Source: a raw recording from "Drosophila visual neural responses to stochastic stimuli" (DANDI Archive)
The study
The authors alter ion channel expression in single cell types of the fruit fly motion-detection circuit and ask how the timing of excitatory and inhibitory inputs relates to the speed tuning of the direction-selective T4 (light edge) and T5 (dark edge) neurons.

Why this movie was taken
It is one of many recordings, not chosen for what it shows and possibly uneventful. Going by its label, the fly (female) is a genetic control carrying the slo (slowpoke potassium channel) overexpression transgene with no target cell type. T4 and T5 in the optic lobe of the living fly express GCaMP6f (brighter when calcium rises), imaged by two-photon microscopy. Left: fluorescence. Right: dF/F against each pixel's 25th percentile in the clip, from -78.9% (black) to +573.8% (white). The session included isolated bars, but what was shown during this clip is not stored. The clip covers 0 to 59.69 s, the first 780 of 12762 raw frames, 4 averaged per frame (about 0.31 s; assumes 13 Hz). Frames appear already motion-corrected, so black margins and jumps can occur; 48 raw frames were moved back. Horizontal stripes or uniform flicker are probably stray stimulus light. No scale; the view may be rotated or mirrored.

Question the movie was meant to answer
Does T4 and T5 calcium change while this control fly views visual stimuli, and if so where and when?

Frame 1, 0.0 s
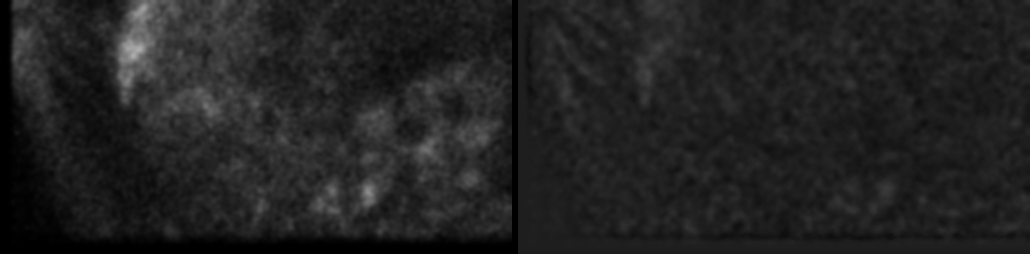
T4 and T5 are the first strongly direction-selective neurons in the fly's motion pathway. T4 dendrites in the innermost medulla layer combine excitatory and inhibitory inputs reporting light edges, while T5 dendrites in the outer lobula do so for dark edges. Offset in space and time, those inputs make the summed depolarization largest for one direction and a range of speeds. Depolarization opens voltage-gated calcium channels, so GCaMP6f brightens. Both types send axons to the lobula plate, where four layers each receive one preferred direction. Slowpoke, a calcium-activated potassium channel, speeds repolarization in many neurons, but here the transgene has no driver in a target cell, so the circuit should behave normally and supply the reference tuning.

At this moment the neurons appear close to resting calcium. GCaMP6f is brightest in a compact strip, probably neuropil packed with T4/T5 processes, and dimmer through the adjoining tissue. The rounded patches in the close-up, some around dark gaps, are probably cell bodies or clustered neurites; T4 and T5 cannot be told apart here. Resting brightness also reflects expression and process density. dF/F sits near zero nearly everywhere, with only a faint elevation along the strip and the streaks beside it, where slight tissue displacement could look the same.

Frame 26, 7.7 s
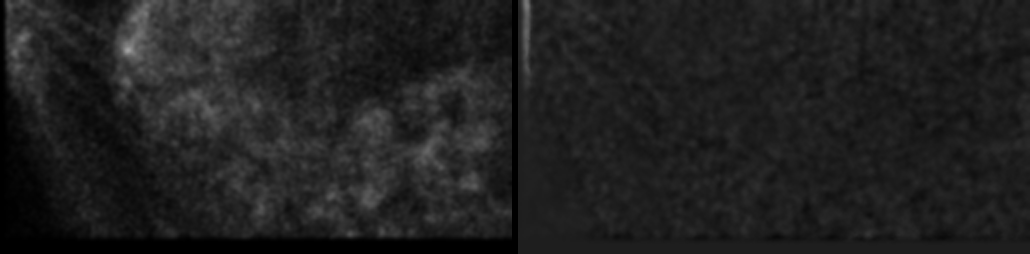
T4 and T5 stay near baseline calcium through most of these seconds, with only a small, brief rise at the start. The compact strip of probable neuropil begins about a third above its later level and is near baseline by about 1.2 s, then only flickers. A faint, diffuse patch of neuropil near the lower margin rises by about a quarter between 0.3 and 1.2 s and is gone by 1.8 s. GCaMP6f can decay that fast as calcium is pumped out, so a weak response could have been ending. Tissue movement may contribute, because a few patches among the probable cell bodies change over the same interval while the image margin shifts and leaves the bright dF/F sliver at the edge.

The fine oblique streaks, probably neurite bundles, come and go in dF/F without spreading into the adjoining neuropil. That suggests slight brain displacement, perhaps from the fly's own movements, rather than calcium travelling along them. The quiet could mean that no effective moving edge crossed these cells' receptive fields, but the stimulus is unknown. The first strip brightness therefore should not be taken as its resting level.

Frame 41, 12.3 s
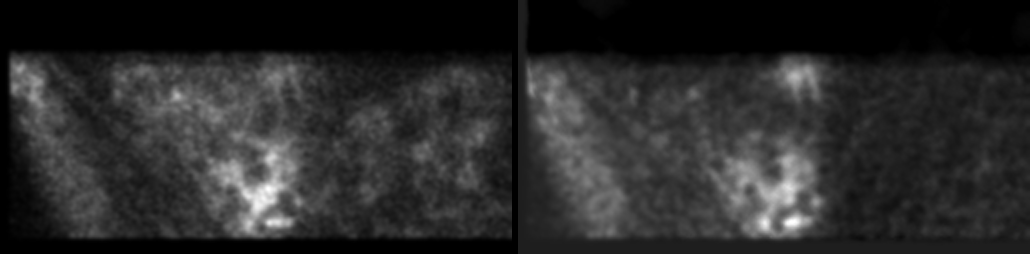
T4/T5 calcium now rises strongly and locally for the first time, and the active site moves over seconds, as expected if a moving edge crosses successive receptive fields in this retinotopic circuit. From about 9.2 s a band along the far-side cluster and an oblique neurite entering the strip rise together. The band peaks at 9.8 s and is near baseline by 11.1 s, while the neurite keeps climbing to 11.4 s, which fits calcium better than the displacement behind the fainter streaks. At 11.4 s the strip doubles in brightness. Activity then leaves it for the neuropil beside it at 11.7 s, and by 12.3 s a larger patch further in, around dark gaps, is nearly threefold brighter.

The separate oblique outer layer is swept in step: its upper part triples at 12.0 s, and its lower part follows by 12.3 s. It may hold T4 or T5 dendrites, with the main neuropil holding their axon terminals. The registered image jumps, so displacement may contribute, but the far-side patches hold position and stay near baseline, favouring real calcium entry. The stimulus remains unknown.

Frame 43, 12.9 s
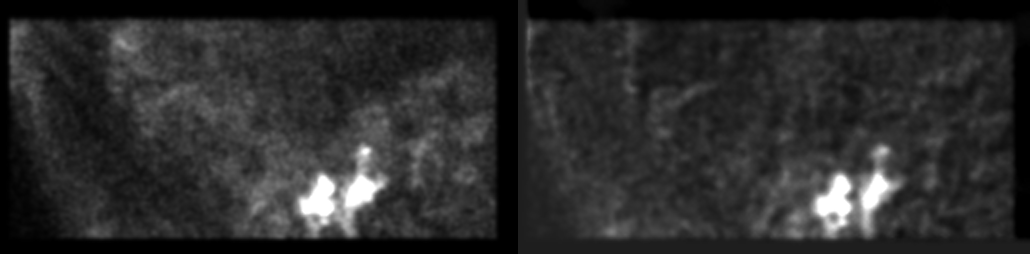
T4/T5 calcium passes from the broad patch to two compact neighbouring sites in turn, both toward the far side, as a moving edge crossing adjacent receptive fields would produce. At 12.6 s the older patch is fading in place and the first compact site is bright. By 12.9 s this site has brightened further without moving, and a second has lit beside it, with a thin process and a small bulb, probably a neurite and a varicosity or arbor tip. Both reach the top of the dF/F scale, close to a sixfold increase or more, so their true peaks are hidden.

Such sharp, strong signals probably reflect a few neurites with heavy calcium entry rather than diffuse neuropil activity. The older patch falls by about half within 0.6 s. In the oblique outer layer the signal shifts toward the lower end by 12.6 s and then halves, so it is still being swept in step with the neuropil. Both falls fit calcium clearance and GCaMP6f decay. The image shifts before 12.6 s but holds nearly steady afterward, so displacement poorly explains the second site. One passage cannot show direction selectivity.

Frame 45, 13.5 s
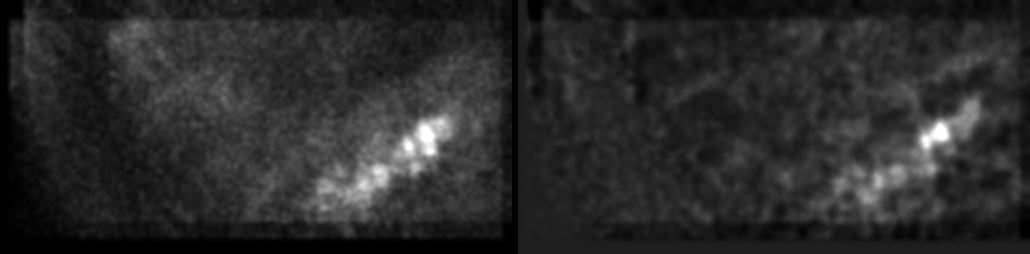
T4/T5 calcium keeps moving along an oblique row of small patches, probably neighbouring retinotopic columns within one neuropil layer, as a bar or edge crossing adjacent receptive fields would produce. The first compact site is already fading by 13.2 s, while the second stays bright and patches further along the row begin to rise. By 13.5 s the furthest of these is brightest, with another lit just beyond it, while the two earlier sites, the thin process and its bulb have dropped to a weak trail. That trail probably combines calcium clearance with slow GCaMP6f decay.

Each patch brightens or fades in place although the image margin shifts, so tissue displacement does not explain the sequence. Steps of a few tenths of a second are also too slow for a voltage signal spreading within one neurite, favouring successive recruitment of different cells. The aligned row makes the earlier "few neurites" reading look too narrow. The tissue off the row stays near baseline.

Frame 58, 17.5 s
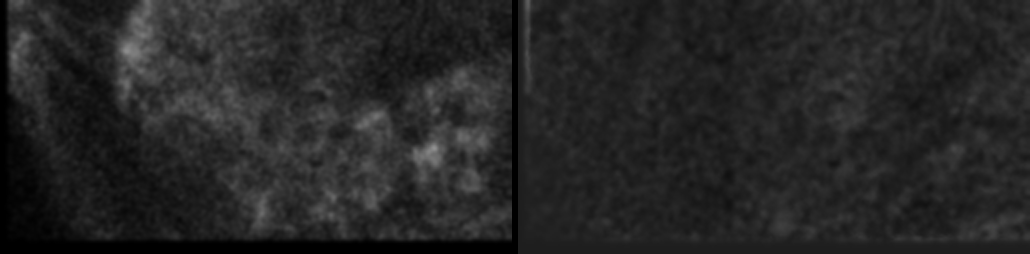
T4/T5 calcium returns toward baseline over these four seconds, ending the response episode. By 14.2 s the oblique row has faded, leaving a compact cluster of three or four spots, probably neurites or axon terminals, with a weaker, diffuse rise in the neighbouring neuropil. The diffuse rise fades first and is almost gone by 15.4 s, while the cluster is still about 80% above baseline then and falls to about a third above it by 16.3 s. That last fall fits calcium clearance plus GCaMP6f decay. The cluster's longer activity could mean its cells were driven later or again, but the stimulus is unknown. The strip brightens by about a third at 15.7-16.0 s and fades again, perhaps a small late response.

The cluster's dip at 14.8 s coincides with a shift of the image margin, so tissue displacement may explain it. At 13.5 s the rounded resting patches were blurred or missing, so movement affects fine shapes there, but the row's order spans much more tissue than the shifts and stands. At 17.5 s the cluster remains visible only about a fifth above baseline, so its remaining brightness is mainly resting fluorescence.

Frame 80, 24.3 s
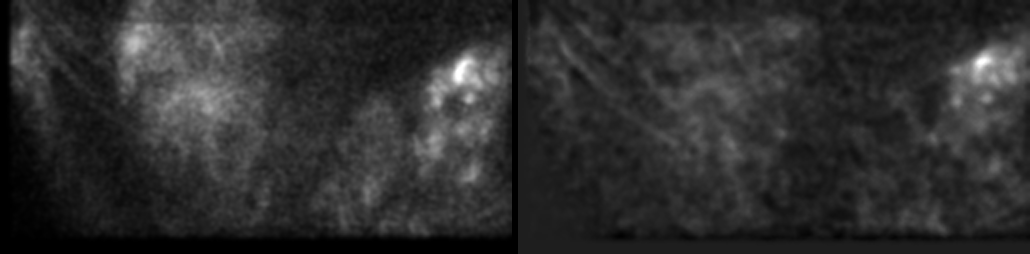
T4/T5 activity starts a second response episode here, first in the far-side cluster and then in the strip, where a sweep sets off as it did in the first episode. Smaller events come before it: the cluster's upper group doubles briefly at 18.5 s, and the neuropil rises by about 30% near 20 and 21.5 s. The cluster then climbs steadily from about 22 s, with small spots around the dark gaps and several parallel processes, probably neurites, bright by 23.1 s. By 23.7 s activity is concentrated in a compact group at its upper end, about threefold above baseline.

Also at 23.7 s the whole strip abruptly doubles, and at 24.0 s an oblique neurite running into it brightens. By 24.3 s the strip has faded while the neuropil beside it has nearly doubled, so calcium has moved on to the next columns, as a moving edge would do. The strip rises before the image margin jumps at 24.3 s, which favours calcium entry over a changed depth. The outer layer rises far less than at 12 s, although it remains in view. The stimulus is unknown.

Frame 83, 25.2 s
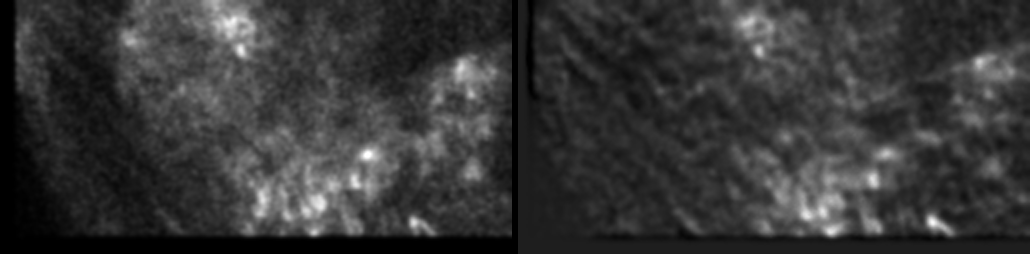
T4/T5 activity now sweeps on through the neuropil between strip and cluster, probably as a moving edge drives neighbouring columns in turn. At 24.6 s two sites light abruptly beyond the diffuse patch of 24.3 s. The larger site, near the tissue's lower margin, fades as calcium rises progressively toward the cluster: adjoining patches at 24.9 s, then by 25.2 s a broken row of small spots ending close to it. The second site moves slightly the other way, toward the strip. Lobula and lobula plate maps should not oppose each other, since the axons joining them do not cross (PMC6797552), so that drift more likely reflects differently tuned cells, lingering calcium or displacement.

The image margin jumps at 24.6 s, yet one small spot above the larger site stays in place through the sweep, so displacement does not explain the progression. The cluster's compact group has been declining since 23.7 s and is about halfway down by 25.2 s, consistent with calcium clearance and GCaMP6f decay. Its cells led this time, whereas the lower spots outlasted the row in the first episode, so they probably sample another part of the visual field or a different motion component.

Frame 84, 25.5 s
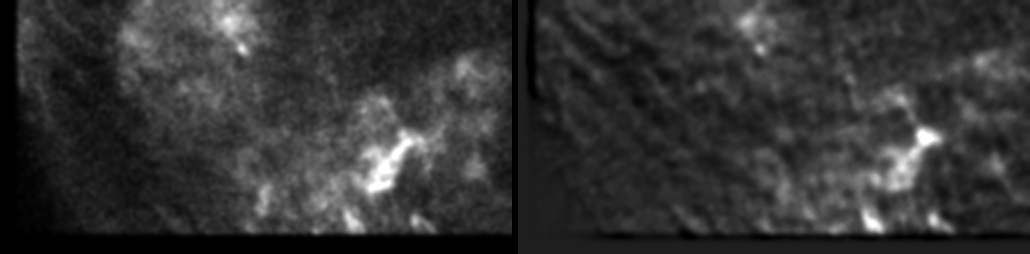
The active front of T4/T5 calcium has moved another step toward the cluster, as expected if an edge leaves one set of receptive fields and enters the next. The broad patches near the lower margin, bright at 25.2 s, fall by about 40% by 25.5 s. The small spots that led the row dim in place, while the tissue just beyond them lights as one connected shape: a lobed patch, a narrow link and an intense tip, with a thin process running back to a weak patch.

This is probably a terminal or dendritic arbor with its connecting neurite, or a few overlapping ones, with calcium entering throughout within one 0.3 s frame. A short process at the lower margin also brightens behind the front, so activity does not follow a single line; its cell may prefer a different motion component. Neighbouring spots hold position, arguing against displacement. The second site near the strip is waning, and the cluster's upper group keeps falling, so the sweep has not re-excited it.

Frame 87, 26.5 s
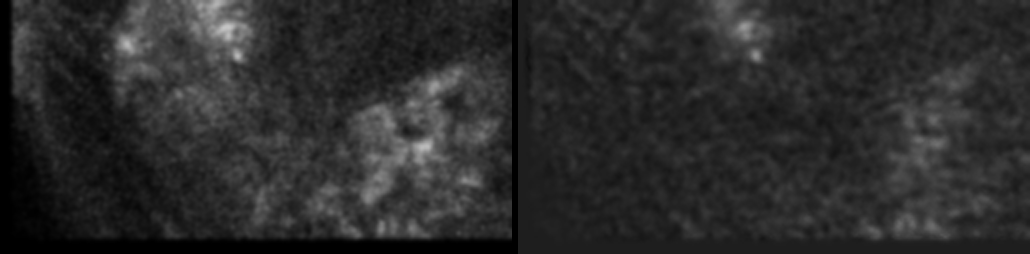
T4/T5 calcium peaks in the connected shape at 25.8 s and then clears, ending the sweep. The intense tip widens and saturates dF/F, the lobed patch brightens, and a new arm reaches a small patch nearer the cluster. The shape now branches around dark gaps, so it is more likely several neurites, or cytoplasm squeezed between unlabelled structures, than one terminal as suggested before. The trailing process at the lower margin is already fading, so activity still leads toward the cluster, where only a faint, thin rim lights beyond the shape.

By 26.2 s the tip, lobe and arms dim together in place, consistent with calcium clearance and GCaMP6f decay once drive ends. The site near the strip declines more slowly and is still about 80% above baseline at 26.5 s.

The outer layer never took part: it stayed within about 45% of baseline through this whole sweep, but more than tripled during the first. T4 responds to brightening and T5 to darkening edges (PMC5582866), and their dendrites lie in different neuropils, so the outer layer may hold dendrites of just one type and this edge may have had the opposite polarity. That is a guess.

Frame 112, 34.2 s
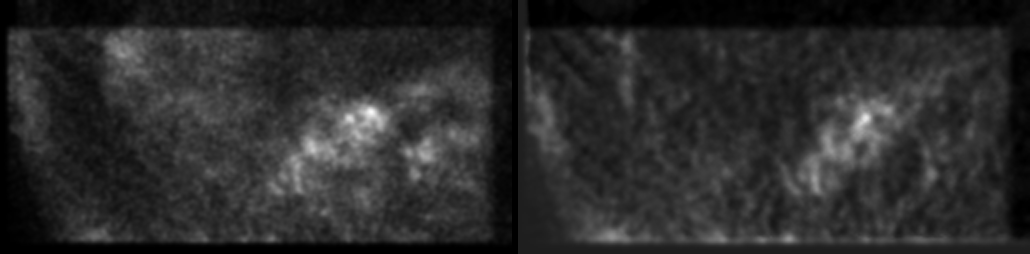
T4/T5 calcium settles to baseline over several seconds, then a third episode begins along the cluster's inner edge. The site near the strip clears slowly, still about 40% above baseline at 28.9 s and low only after about 29.5 s, so some of its cells were probably driven longer than those on the sweep's path. The outlines around the cluster's dark gaps at 30.2 s, paired bright and dark across the tissue, fit displacement better than calcium, and they vanish by 31.7 s.

At 33.2 s, after a quiet frame, the upper part of the inner edge and a few spots in the cluster brighten. Activity then steps down the edge: a row of spots at 33.5 s, and at 33.8 s a bright band lower down, more than threefold above baseline, as the upper part fades. By 34.2 s that band is fading and calcium reaches further toward the strip. This order suggests an edge driving neighbouring columns in turn, now moving away from the cluster. The image jumps at 34.2 s, and the lower outer layer begins to rise there, but the earlier steps precede the jump and so favour calcium entry.

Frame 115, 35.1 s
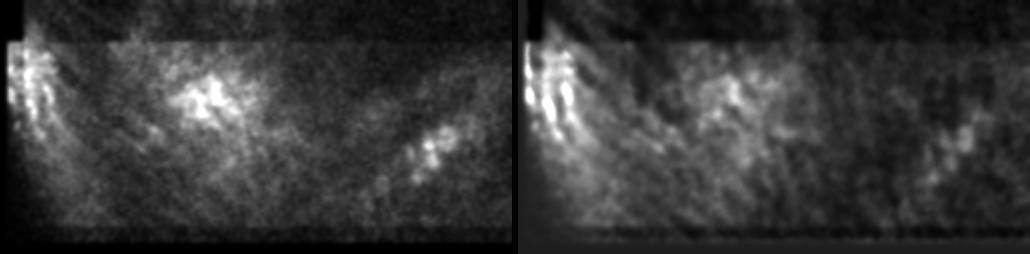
T4/T5 calcium now sweeps through two places at once, as a single moving edge would drive two retinotopic arrays. In the neuropil, the band near the cluster fades at 34.5 s as spots and a short process light on its strip-facing side. The active group moves further that way at 34.8 s, and by 35.1 s is a broader patch nearer the strip, about threefold above baseline. This runs opposite to the 12 s and 25 s sweeps. It also began along the cluster's inner edge, whereas those passed in a parallel stratum farther from it. Cells preferring opposite directions do end in separate lobula plate layers (PMC5582866), so different T4/T5 subtypes were probably active.

The outer layer rises about sixfold at its lower end at 34.5-34.8 s, then along its length to saturated parallel streaks at its upper end, probably neurites, as the lower end dims. That too reverses its order at 12 s. It is probably a dendritic layer of T4 or T5. An oblique neurite between the two regions is brightest at 34.8 s.

The image margin jumps at 35.1 s, but the cluster holds position, so displacement explains neither progression.

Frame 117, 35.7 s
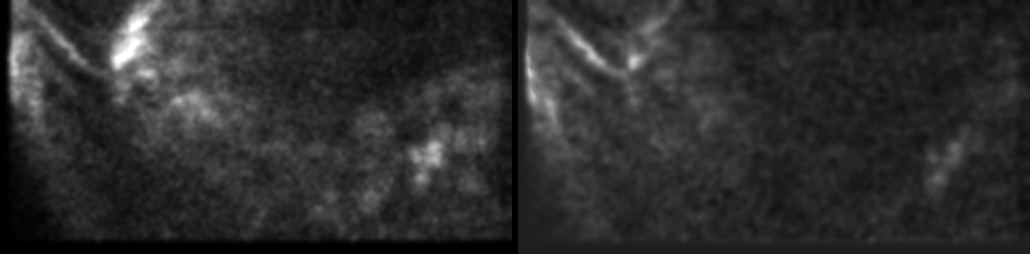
The T4/T5 sweep reaches the strip and is dying away elsewhere, as expected if the edge drives the last columns along this path and leaves the receptive fields behind. At 35.4 s the neuropil patch narrows while small spots light between it and the strip. By 35.7 s patch and spots have mostly faded in place, and the strip is more than twice its baseline brightness along its whole length. The upper outer layer is at its peak at 35.4 s and falls by half in the next frame, consistent with calcium clearance and GCaMP6f decay.

Two parallel neurites are active at 35.4 s. The one farther from the strip then fades, while the one reaching the strip's lower end brightens. This probably reflects successive recruitment of neighbouring T4/T5 fibres joining the two regions, following the same direction as the neuropil sweep.

Part of the strip was outside the image until the jump at 35.7 s, so its exact onset is hidden. Its rise is well above the resting level it had in the same position earlier, however, so calcium entry explains it better than resting signal coming back into view.

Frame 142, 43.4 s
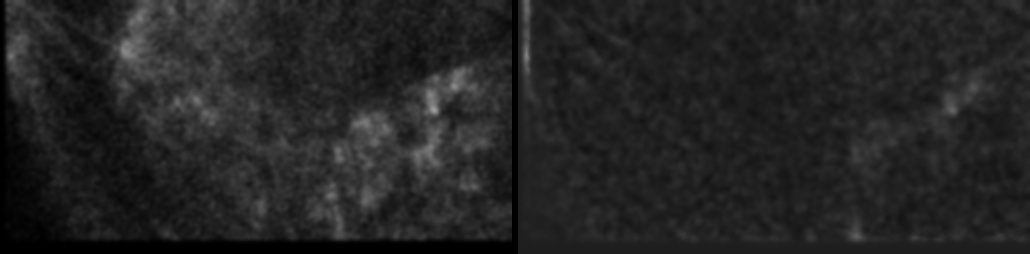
T4/T5 calcium falls back to baseline over about two seconds and then stays there, apart from two brief events along the cluster's inner edge. The strip drops from more than double to about a third above baseline by 36.3 s and to rest by 36.9 s. The neuropil patch and oblique neurite clear equally fast, whereas the outer layer fades more slowly, until about 38 s. These falls fit calcium clearance and GCaMP6f decay. A small row of spots in the cluster remains raised, then fades to baseline by 39.4 s, so a few cells were probably driven late or longer.

At 40.3 s spots on the cluster's upper inner edge brighten by about 70% and are back within 0.6 s, much like the brief event there at 18.5 s. At 43.4 s the same edge, and a thin process near the lower margin, brighten more weakly in both fluorescence and dF/F while the cluster keeps its arrangement, favouring calcium entry. Such events may be weak responses or spontaneous activity. Far-side tissue also rose near 9.8, 23 and 33 s, before wider activity, so another stimulus pass may be starting.

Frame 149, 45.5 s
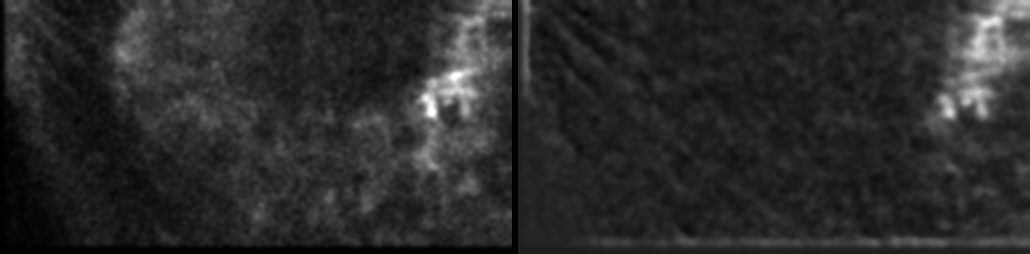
T4/T5 calcium rises abruptly in the far-side cluster, probably because an effective edge reached the receptive fields of many neighbouring cells almost together. At 45.2 s only a diffuse patch near the image's far border and a few small spots begin to rise. By 45.5 s a continuous, ladder-like band around dark gaps runs down to the cluster's inner edge, three- to fourfold above baseline on average. Its upper part was almost dark at rest, so these fine processes probably hold little resting signal and show up only when calcium enters.

The lower cluster rises little, keeping its spot arrangement, and the strip does not rise. A local response therefore explains this better than the small image shift, which does account for the reappearing oblique streaks. The inner-edge rise at 43.4 s peaked at 43.7 s and had faded by 44.3 s. Faint patches followed at 44.6-44.9 s, slightly nearer the strip, and then died out. It was therefore a separate small event rather than the continuous start of this response.

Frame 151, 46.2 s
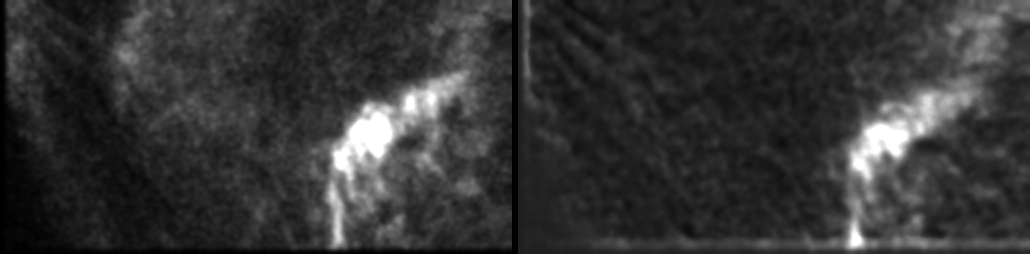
T4/T5 calcium sweeps from the ladder-like band along the cluster's edge toward the lower margin, as expected if an edge drives successive columns of one curved neuropil layer. At 45.8 s the ladder is still bright while calcium extends along the edge, with a weaker rise already in the bend and the process below it. By 46.2 s the ladder has fallen by almost half, the bend saturates dF/F and the process is bright down to the border. The early weak rise suggests overlapping recruitment, probably from broad receptive fields or averaging within each frame.

The dark gaps beside the bend hold position and the strip stays quiet, so displacement is unlikely. The fading ladder fits calcium clearance plus GCaMP6f decay. Such a continuous band looks more like densely packed T4/T5 arbors than cell bodies, at least along this edge. The near-simultaneous onset I described at 45.5 s was therefore probably just the start of a sweep, though the stimulus is unknown.

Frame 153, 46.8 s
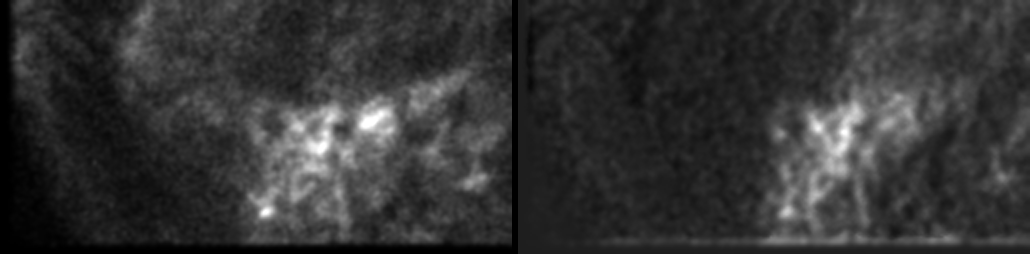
T4/T5 activity leaves the bend and moves toward the strip, as expected if the edge now drives the next columns of the neuropil. At 46.5 s the bend's bright core shrinks and the process below it dims, while calcium rises weakly in small spots on their strip-facing side. By 46.8 s that side holds a broad mesh of forked processes around dark gaps, with a separate spot nearer the lower margin. The mesh is less intense than the bend was, probably because calcium is shared among many fine arbors.

The image margin jumps at 46.8 s, so a changed depth may shape the mesh and exaggerate the bend's fade. Its first spots preceded the jump, however, and the bend and thin process remain recognisable nearby, favouring real calcium entry. The direction matches the 35 s sweep, so this may be a repeat of similar motion. The path along one curved layer toward the lower margin that I described at 46.2 s was too narrow, since activity also crosses toward the strip.

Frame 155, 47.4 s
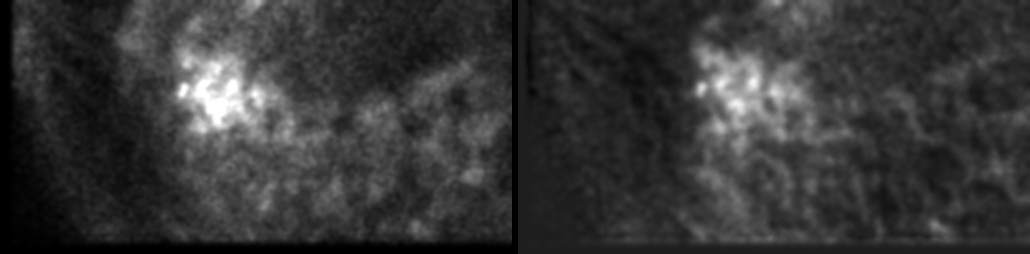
T4/T5 calcium continues toward the strip and concentrates in the neuropil beside it, as expected if the edge drives the next retinotopic columns in turn. At 47.1 s the mesh has given way to two short rows of spots on its strip-facing side. By 47.4 s these are weak, and a broad, knotted patch glows next to the strip. Its peak fluorescence is higher than the mesh's while its peak dF/F is only comparable, so these columns probably hold somewhat more resting GCaMP6f, from denser processes or stronger expression.

The frame at 47.1 s is blurred, probably by movement, so the exact shape of the rows is uncertain. The far-side cluster keeps its arrangement and is only about 40% above baseline, which makes displacement a poor explanation for the advance. Crossing from bend to this patch takes about 1.2 s, close to the 35 s sweep, supporting motion in the same direction at similar speed. It is not a plain repeat, however: the outer layer stays at baseline, whereas at 35 s it rose several-fold. The edge may have had the opposite polarity, driving the other of T4 and T5. A separate patch at the upper border also rises at 47.4 s, possibly another fibre group being recruited.

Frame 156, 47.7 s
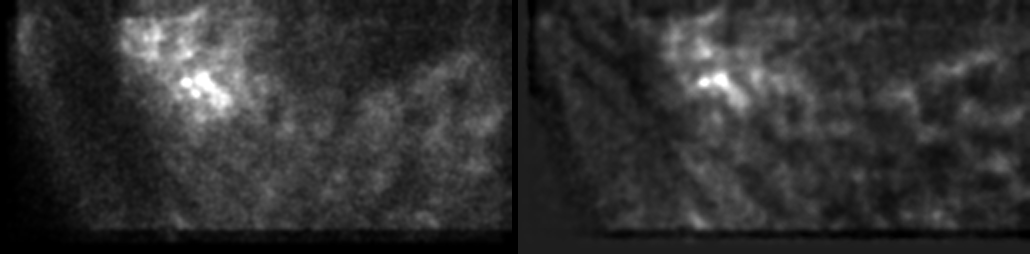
T4/T5 calcium moves within the patch beside the strip, leaving its far side and spreading to the strip's border, as expected if the edge is leaving these columns for the last ones on this path. The lower and far-side neuropil falls by about half within one 0.3 s frame. The neuropil next to the strip stays about threefold above baseline, with a few compact spots and a short oblique band bright in both fluorescence and dF/F. These are probably neurites or arbor tips driven last or most strongly, standing out as the tissue behind them clears.

The strip has only begun to rise, about 20% above baseline, though the tissue touching it is already bright. The image margin jumps and the oblique streaks return, so displacement may blur the boundary between them. The core stays close to its earlier position, favouring real calcium there. The patch at the upper border also stays bright, nearly double its baseline, which supports its recruitment by the same sweep.

